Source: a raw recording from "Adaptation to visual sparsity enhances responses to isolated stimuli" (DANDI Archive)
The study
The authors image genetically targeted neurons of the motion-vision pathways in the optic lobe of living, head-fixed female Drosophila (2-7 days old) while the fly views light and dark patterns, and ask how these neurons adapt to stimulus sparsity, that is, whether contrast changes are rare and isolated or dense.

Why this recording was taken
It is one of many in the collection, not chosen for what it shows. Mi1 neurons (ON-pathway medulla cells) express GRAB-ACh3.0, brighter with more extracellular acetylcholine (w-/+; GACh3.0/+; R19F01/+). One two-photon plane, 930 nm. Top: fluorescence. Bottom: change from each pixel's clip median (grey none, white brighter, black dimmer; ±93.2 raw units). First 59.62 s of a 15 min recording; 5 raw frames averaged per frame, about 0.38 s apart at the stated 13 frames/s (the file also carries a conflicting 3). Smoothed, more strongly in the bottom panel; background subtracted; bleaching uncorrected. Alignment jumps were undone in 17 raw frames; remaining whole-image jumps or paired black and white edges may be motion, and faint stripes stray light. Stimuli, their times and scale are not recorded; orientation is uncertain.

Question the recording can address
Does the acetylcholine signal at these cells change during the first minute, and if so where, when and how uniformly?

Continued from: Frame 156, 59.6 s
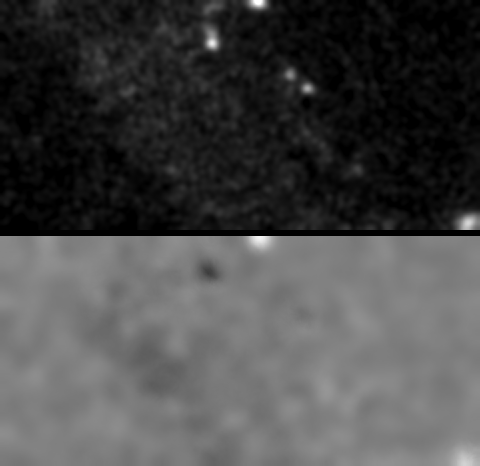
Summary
Mi1 neurons carry ON signals through the medulla columns and, from other work, are cholinergic and contact T4 (PMC5435463). The sensor on their membranes reports acetylcholine outside the cell, either arriving at Mi1 or released by Mi1 and its neighbours.

Both strands of arbors, probably two medulla layers, begin about 60% above their one-minute median and lose most of that excess by about 1.2 s, through clearance, early bleaching or both. Seven short pulses follow at 4.2, 6.2, 8.1, 10.0, 12.3, 14.2 and 16.2 s, about 2 s apart, lifting the neuropil to 43% at first and 15-20% later. The neuropil is then quiet from 16.5 to 24.2 s. A slower, patchy rise builds to a peak of about 41% at 27.3 s, and a weak residue moves along the neuropil to one end by about 32 s.

Later bouts, at 38.8, 46.5 and 55.4 s, favour that end and are followed by dips of 13-20% below the median. Acetylcholine is probably released in short, stimulus-timed bouts and then cleared by acetylcholinesterase and diffusion. Movement and focus changes alter the fine pattern, and some falls are faster than the sensor's known unbinding.

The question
Largely answered. The sensor signal on these cells changes repeatedly during the first minute. It is raised in both strands during the early pulses, low between them and from 16.5 to 24.2 s, raised throughout at 27.3 s, and concentrated at one end at 38.8, 46.5 and 55.4 s.

The best evidence for acetylcholine is timing: three of four other flies with this sensor share most of the early pulses, and all four brighten near 27, 38, 46 and 56 s, although their movements differ. The compact spots do not follow these times, and the surrounding field changes little, so laser power and stray light are poor explanations. Similar tissue shifts at 40.4, 51.9 and 58.9 s leave the arbors dim. A small focus contribution to single events is not excluded. Without stimulus records, the movie cannot say what was shown or demonstrate adaptation to sparsity. If the file's other frame rate, 3 frames/s, were true, every interval would be about four times longer.

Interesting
1. Early pulses recur about every 2 s across most of the neuropil, and later bouts are rarer and local. The stimulus probably changed from a repeated full-field pattern to a localized or moving one. I am confident of the shared timing, moderately sure of the cause. The stimulus log would settle it. The pulses shrink in this fly but not consistently in the others, so adaptation is not shown.

2. Raised signal often forms loops around dimmer centres, as at 0.0, 6.2 and 54.6 s. Mi1 arbors may surround column cores that lack sensor, or release may be concentrated at column edges. My confidence is low to moderate, because smoothing and noise can make rings. A second-colour membrane marker in Mi1 would separate sensor layout from release.

3. Dips follow the 38.8, 46.5 and 55.4 s bouts, lasting about 1.5-4 s. Tonic release may fall, perhaps through inhibition, a dark phase of the stimulus or transmitter depletion. My confidence is moderate, since at least one other fly also falls well below its median after its late bouts, but drift and slow bleaching could add. Averaging many stimulus-locked responses, with and without blocking Mi1 output, would test this.

